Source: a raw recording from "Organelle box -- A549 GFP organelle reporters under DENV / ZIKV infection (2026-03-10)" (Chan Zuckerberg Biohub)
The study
Live A549 human lung adenocarcinoma cells, each well carrying one GFP-tagged organelle marker, were imaged every 6 hours on a spinning-disk confocal in two uninfected wells, a Dengue-virus well and a Zika-virus well. The collection allows organelle markers and label-free appearance to be compared across these conditions.

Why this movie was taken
It is one field of an uninfected control, well B3; nobody chose it for what it shows. Left: GFP-tagged ACTB, a marker for the actin cytoskeleton, as a maximum projection that may not span the cells' whole depth, shown with gamma 0.7 and fixed contrast; the brightest parts can saturate. Right: label-free phase reconstructed from brightfield, one plane. Scale 0.353 µm per pixel. There are only four frames, at 0, 6, 12 and 18 h after the first; the archive says only that filming began a few hours after virus was added to the infected wells. Cells can move, divide or detach unseen between frames. Bleaching, drift and focus are not corrected. Fields of one well may overlap and are not independent replicates.

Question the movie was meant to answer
Without virus, what do the cells' number, position, shape and ACTB signal do over 18 h, as a baseline for the infected wells?

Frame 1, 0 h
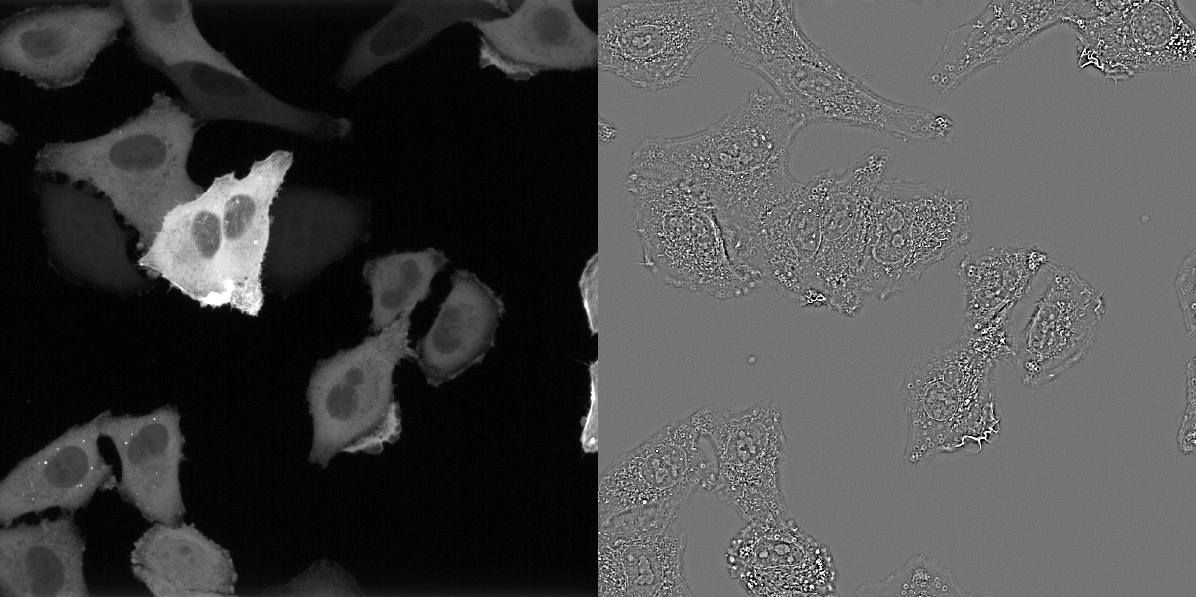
A549 cells are flat, adherent epithelial-type cancer cells that crawl and divide when they have space. Their β-actin cycles between soluble monomers and filaments: branched networks push out lamellipodia and ruffles, bundles support filopodia, and contractile filaments retract the rear and later divide the cell. GFP-ACTB reports both pools, so its diffuse signal is probably largely monomer, while bright edges mark concentrated filaments or folded membrane. This uninfected well shows how much cells move, divide and remodel actin without virus.

At the start the culture is sparse, with about 20 cells, some cut by the field's edge, in loose clusters beside open substrate. Most have a cytoplasmic haze and few obvious stress fibres. Most nuclei are darker, as expected when actin is exported from the nucleus (exportin-6, PMC6694222), but in a few cells the nuclear area is as bright as the cytoplasm. Several cells are ruffling: ACTB-rich margins coincide with sharp folds in phase, suggesting active protrusion. Fine spikes along other edges could be filopodia or retraction fibres.

Tagged-actin level varies greatly between neighbours; the faintest cells look just as substantial in phase, so brightness probably reflects expression more than total actin. The brightest cell appears to hold two nuclei with no actin boundary between them, suggesting failed cytokinesis, or unresolved sister cells. Filaments across these nuclei may lie above or below them, since the projection merges depths. A ruffling cell has a second nuclear body, about 7 µm across beside an 11 µm nucleus and almost touching it, so a nuclear lobe or second nucleus is likelier than a micronucleus. No cell is clearly rounded for mitosis.

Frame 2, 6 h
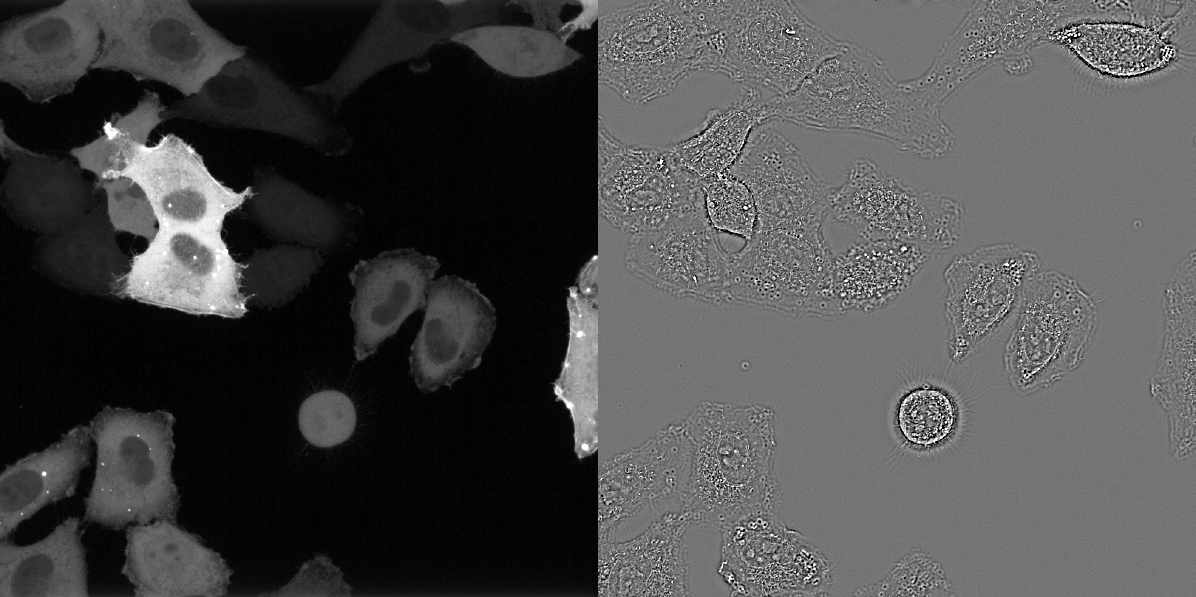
The culture is proliferating as well as crawling. Near the centre, a cell has rounded up, probably the ruffling one with the divided nucleus. Its ACTB haze now fills most of the former nuclear area, suggesting that the nuclear envelope has broken down in mitosis; the faint darker patches left inside may be chromosomes. Fine radial fibres mark where its spread margin withdrew; in other cells, such actin-rich retraction fibres keep a dividing cell anchored as it rounds (PMC7614879). A smooth, phase-dense cell near the top is probably rounding too: its ruffles and dark nucleus are gone, and it also trails fine fibres.

Three pairs suggest that other cells divided unseen. Beside the brightest cell, the moderately labelled neighbour has been replaced by two small, phase-dense cells of similar brightness. The faint neighbours on either side have each become two faint cells in contact, though on the outer side, near the field's edge, the second could have crawled in.

The brightest cell has shifted its ruffling toward the opposite end and gained an ACTB-rich cable along its former ruffling side, suggesting reversed polarity. It also shows about a dozen bright puncta, against a few before. Its nuclei have moved apart across a waist with no visible boundary, which leaves open one binucleate cell or two closely joined sisters.

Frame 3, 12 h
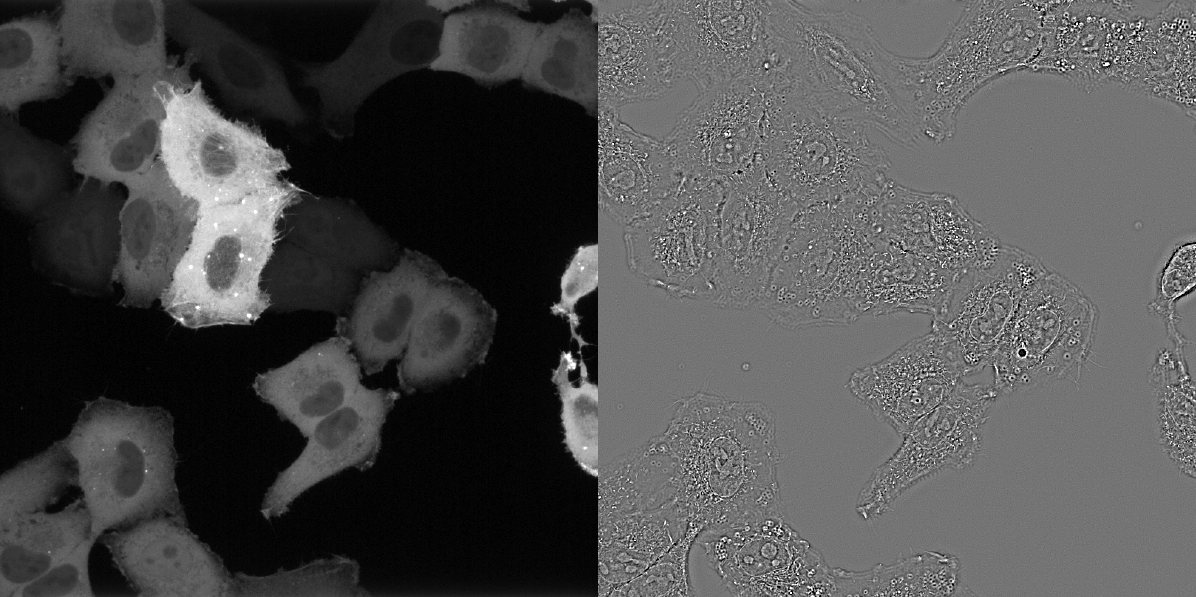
Both cells suspected of mitotic rounding have evidently divided. The round central cell has become two spread daughters of similar ACTB brightness whose nuclei lie close together across their shared boundary. The nuclei are dark again, at roughly half the cytoplasmic signal, so nuclear envelopes have probably re-formed and nuclear export again keeps tagged actin low inside. One daughter already has a long tapered process, so division, reattachment and spreading all fit within six hours. The smooth cell near the top is likewise replaced by two adherent cells, one with a two-lobed nucleus. At the lower-left corner, where one nucleus was in view, two now lie side by side across a sharp border, probably another division, although a cell could have entered from outside.

The brightest "binucleate" cell now shows a thin seam between its nuclei, so it is more likely two tightly joined sisters. ACTB filaments cross the upper nucleus and fan out beside the seam, probably contractile or adhesion-linked bundles.

The earlier daughter pairs have flattened and enlarged. Spreading, crawling and added cells raise the covered substrate from about 43% to 55% and link the upper-left cluster to the central cells.

At the right edge, two cells that abutted at 6 h have retracted from each other, one into a compact, phase-dense body, leaving ACTB-rich strands between them. Each seems to have a dark nucleus, which favours contact rupture and retraction over a division in progress, but the cropped view cannot settle it.

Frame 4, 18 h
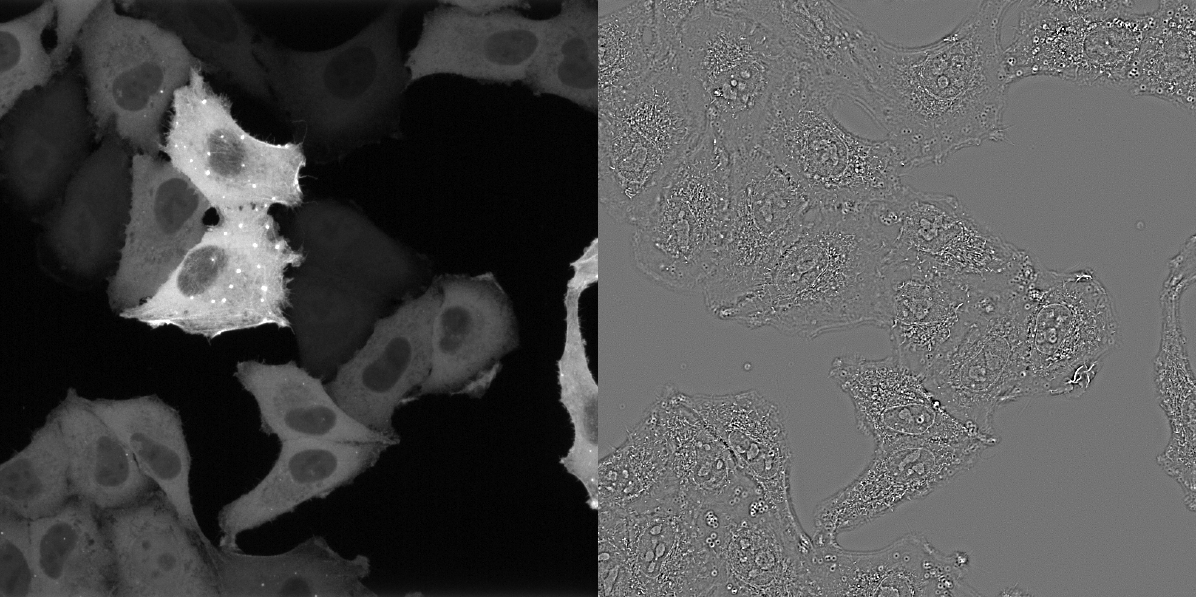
The culture is still spreading, and its cell contacts are being remodelled. The brightest sisters are pulling apart: gaps perforate their seam and openings flank it, leaving short ACTB-rich bridges, probably remaining adhesions under tension. This supports two cells. The lower sister has parallel filament bundles running from corner to corner along its free edge, while the upper sister's free flank curves inward between anchored corners under an ACTB-rich rim; both patterns suggest contractile bundles under tension. Bright puncta have become more numerous in the pair, now about two dozen; they may be actin clusters or tagged-protein aggregates.

The central daughters have separated their nuclei across a distinct boundary, and one's tapered process now reaches the lower-left cluster. There, a broad cell has apparently been replaced by two similarly labelled cells sharing a straight border, probably after an unseen division. With the cells around them they have closed most gaps, so this cluster is now an almost continuous sheet. The pair above the central daughters has also stretched apart, with its outer cell ruffling.

At the right edge, the retracted cells have flattened again around a gap, and one sends a broad process toward the other, favouring reversible retraction over death. About 25 cells have a nucleus in view, none is clearly rounded, and cells cover about 63% of the field, so the uninfected baseline combines proliferation, movement and actin remodelling.

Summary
Adherent A549 cells spread and crawl using actin. Branched networks push ruffles forward, bundles tension edges, and cortical actin is thought to drive mitotic rounding. GFP-ACTB reports monomer and filament together, so most cells show haze with dark nuclei and brighter margins. At 0 h, loose clusters bordered open substrate and several cells ruffled. By 6 h, one cell had rounded, its nuclear exclusion lost and retraction fibres left behind; three neighbours of the brightest cell had apparently been replaced by daughter pairs. By 12 h, that round cell and a smooth cell near the top had each become two spread cells, and a probable pair had appeared at the lower-left corner; another followed nearby by 18 h. The brightest, apparently binucleate cell showed a seam at 12 h, and by 18 h gaps perforated it, leaving bridges between probable sisters. The upper-left and central clusters had joined by 12 h, while contacts kept remodelling to 18 h. Two touching cells at the right edge retracted from each other by 12 h and flattened again by 18 h. Probable daughters usually matched in tagged-actin level, as expected if sisters inherit similar expression.

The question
The movie answers partly. Cells with a nucleus in view rose from about 17 to 25, or from about 22 to 28 if cut-off cells count, and cell cover grew from about 41% to 63% of the field. Rounding at 6 h and paired cells at 12 h show that division contributed, although entry and exit also affect the count. Cells shifted locally and linked clusters by 12 h; most stayed flat apart from transient rounding or retraction. ACTB haze within cells showed no obvious field-wide change (the brightest pair's typical level stayed within several percent), while edges, bundles and puncta changed. No death was clear. Six-hour gaps prevent speeds and certain lineages, uncorrected bleaching and saturation limit intensity comparison, and one field cannot define the baseline or show any viral effect.

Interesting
1. The brightest sisters gain puncta: about 3 at 0 h, 12 at 6 h, 17 at 12 h and 24 at 18 h, while their spread area grows only about 1.6-fold. These could be tagged-actin aggregates or real actin clusters. Dimmer lower-left cells also have some, so expression alone may not explain them. The increase is fairly certain, its cause not. Test with phalloidin, an untagged line and photobleaching recovery.

2. The cell that probably rounded at 6 h had a two-part nucleus at 0 h, its smaller part over half as wide as the larger, yet both probable daughters have single nuclei at 12 h; one daughter of the smooth top cell instead shows a two-lobed nucleus, still lobed at 18 h. Envelope breakdown and re-formation might erase or create lobes at each division. Confidence is low to moderate, because lineages went unseen and a small part could be hidden. Test with DNA and nuclear-envelope labels at minute intervals.

3. Nuclear exclusion of tagged actin differs between neighbours. One lower-left cell, apparently undivided throughout, has nuclear haze equal to its cytoplasm at 0 and 18 h, against roughly 0.4–0.7 in most measured nuclei; its small dark bodies coincide with nucleoli in phase, so its nucleus is not fragmented. Some of the faintest cells also lack dark nuclei, but another equally faint one has a clear dark nucleus, so expression alone does not explain it. Actin import by importin-9 and export by exportin-6 (PMC6694222) may be balanced differently, or cytoplasm over the nucleus may hide the exclusion. The difference is fairly certain, its cause not. Test with confocal z-stacks, a DNA label, untagged-actin staining and exportin-6 knockdown.

